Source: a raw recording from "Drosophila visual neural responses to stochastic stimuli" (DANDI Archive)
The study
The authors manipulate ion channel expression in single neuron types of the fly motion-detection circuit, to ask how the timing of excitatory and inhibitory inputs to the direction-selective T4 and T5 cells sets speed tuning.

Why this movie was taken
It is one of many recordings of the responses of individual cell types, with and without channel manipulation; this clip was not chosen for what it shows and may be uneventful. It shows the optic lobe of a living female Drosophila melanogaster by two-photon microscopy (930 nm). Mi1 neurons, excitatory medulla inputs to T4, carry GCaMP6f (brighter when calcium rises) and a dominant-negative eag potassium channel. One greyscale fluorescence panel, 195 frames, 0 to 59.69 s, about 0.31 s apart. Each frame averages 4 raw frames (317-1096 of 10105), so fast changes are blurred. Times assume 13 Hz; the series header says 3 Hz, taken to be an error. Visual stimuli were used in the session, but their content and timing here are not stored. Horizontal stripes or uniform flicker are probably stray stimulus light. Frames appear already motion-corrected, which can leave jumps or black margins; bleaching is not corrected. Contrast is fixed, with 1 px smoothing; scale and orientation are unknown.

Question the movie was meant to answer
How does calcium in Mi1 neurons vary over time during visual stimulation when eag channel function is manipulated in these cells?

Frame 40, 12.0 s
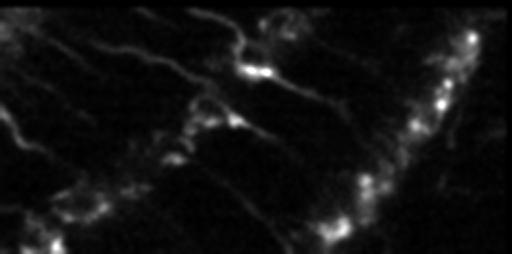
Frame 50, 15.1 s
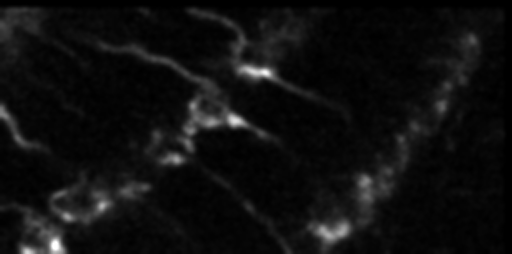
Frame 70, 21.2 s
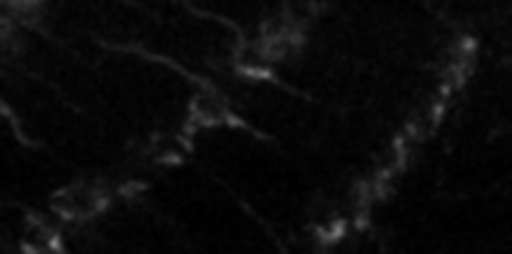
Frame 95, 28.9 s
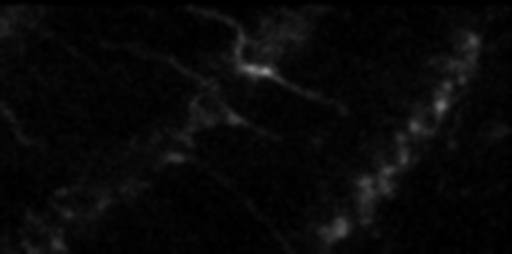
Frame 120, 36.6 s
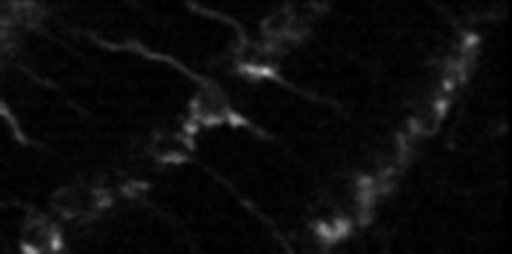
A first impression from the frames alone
The end terminal fires its largest later calcium rises about every 10 s, with no matching change in total light. Seen: after the light-on peak at about 12.3-12.9 s, the end terminal is strongest near 22.2-22.8, 32.3-32.6, 42.5-42.8 and 52.6-52.9 s. Its side branches also fill in these frames. The notes treated each rise separately as local input, but the spacing is close to 10 s each time. The background shows no comparable flicker at 22.5, 32.6 or 42.6 s; it had recovered before the 52.9 s peak. Inference: a local part of the stimulus may repeat about every 10 s (a repeated noise sequence). Otherwise this could be a slow rhythm of about 0.1 Hz from network state, behaviour or tissue pumping. If the stimulus repeats, the clip contains repeats from which response reliability could be measured. The pattern was noticed after the fact on few cycles. Other rises (19.4, 24.0, 37.8, 50.2 s) fall between these peaks, though those coincide with background brightening.

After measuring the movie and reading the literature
A 10-second calcium beat follows the stimulus schedule
In one fly, one nerve ending brightened at all four times that stray light from the screen changed from slow flicker to a steadier state, about every 10 seconds, so the beat most likely follows the stimulus schedule and not an inner rhythm.

Two limits come first: the stimulus file is missing, so the cause is inferred from stray light, and the calcium event was counted in one fly over four cycles.

The beat is real. The end terminal, its side branches and the nearest bead brighten near 22.5, 32.6, 42.8 and 52.9 s, about 10.15 s apart. Lag-33 autocorrelation is 0.58, 0.41 and 0.62 after background and shift are regressed out. Shift, sharpness and two other cells do not explain it, though that margin is narrow.

The first reader compared calcium with mean background. The mean hardly changes over the cycle, but its flicker does, for about 5.5 s in each 10 s. In the steadier halves, stripes of fixed spacing strengthen, and they mark the switches sharply at 21.85, 31.69, 41.84 and 52.00 s. The terminal reaches half-rise 0.1-0.6 s after 4 of 4 of these and rises 1.7- to 2.5-fold, against 0.8- to 1.1-fold at 4 flicker-on edges. Flicker change-points taken cycle by cycle are more ragged and disagree in the first and third cycles. Three of five other flies show the same alternation, so it belongs to the stimulus.

The rise is strongest here but not confined here. The next two beads rise in 4 of 4 and several other regions in 3 of 4, more weakly at first.

A repeated noise sequence is not supported: flicker correlations between cycles run from -0.22 to 0.48, below the 0.53-0.85 of an injected repeat, and the terminal does not repeat within the flicker half. A purely local repeat is not excluded.

The mechanism is untested. In this fly Mi1 tissue is dimmer in flicker in 3 of 4 cycles; in three other flies it is brighter in 16 of 16, and 0 of 3 show the flicker-off rise, where an injected doubling was found. A local bright element or a rebound would fit equally. The eag construct cannot be judged: 0 of 2 other eagDN flies show the rise and neither control clip could be assessed.

Could the handling of the data have made it? This is one plane, with no projection. Averaging four raw frames blurs timing to about 0.3 s and could hide fast flicker in the steady half, but cannot create a 10 s cycle that also appears in background far from the terminal. The excerpt is 780 of 10105 raw frames, so persistence is unknown.

The source paper could not be opened. The nearest paper read, PMC13211874, already shows transient Mi1 calcium to light steps. This is an ordinary stimulus-locked response whose schedule can be read from stray light.

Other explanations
1) Repeated noise sequence (first reader's lead): not supported, not excluded. Needed test: correlation of flicker across cycles. Main background lag-33 r=-0.11; pairwise cycle r 0.26, 0.48, -0.16, -0.11, 0.35, -0.22 against 0.53-0.85 for injected repeats. Two pairs (0.48, 0.35) are not small. The terminal inside the flicker half does not repeat (0.05, -0.01, -0.48, -0.10). A local pattern invisible in the mean stays possible. About 5%.
2) Intrinsic 0.1 Hz rhythm: it would have to match the screen's period and phase in 4 of 4 cycles. About 2%. Broader rises in other cells do not favour it, since they follow the same switch.
3) Motion, focus or stray light: not supported as the main cause. About 1%.
4) eag dominant negative as cause: cannot be tested. 0 of 2 other eagDN flies show the rise; 0 of 2 control clips could be assessed.

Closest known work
Nearest opened: PMC13211874 (passages). Mi1 GCaMP6f gives a transient then a plateau to full-field light and returns to baseline at light-off; silencing C2 enlarges it; ternary noise maps receptive fields. Same: transient ON calcium in Mi1, under feedback suppression. Differs: light steps and noise, no flicker-to-steady switches in the passages read. Left as new: only that one Mi1 terminal in one fly rises at 4 of 4 such switches.
PMC8967382 (opened, passages): transient plus sustained luminance-step responses in L1; different cell.
PMC11450186 (opened, passages): luminance gain control in transmedullary neurons; no match found.
PMC8371135 (not opened; abstract): contrast opponency in OFF inputs; different cells.

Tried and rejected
Mean background as driver: no lag-33 autocorrelation. Repeated noise at about 10 s. Shift, defocus, global activity. Rise in the other flies: 0 of 3. Moving the assumed edge 0.6-0.9 s earlier raises the largest pixel excess there to 0.24-0.56 in up to 5.5% of bright pixels, but that window overlaps the flicker half. My first claim that next-door beads lack the rise was wrong and is withdrawn: they rise weakly in 4 of 4. The first-cycle edge differs by method (20.6-22.1 s). cup235 and deep340 were not significant across the fixed window (p about 0.27) although they rise in 3 of 4. The 37.8 and 50.2 s rises coincide with background brightening (z 2.6-3.0 and 1.4-2.4) and were not counted.

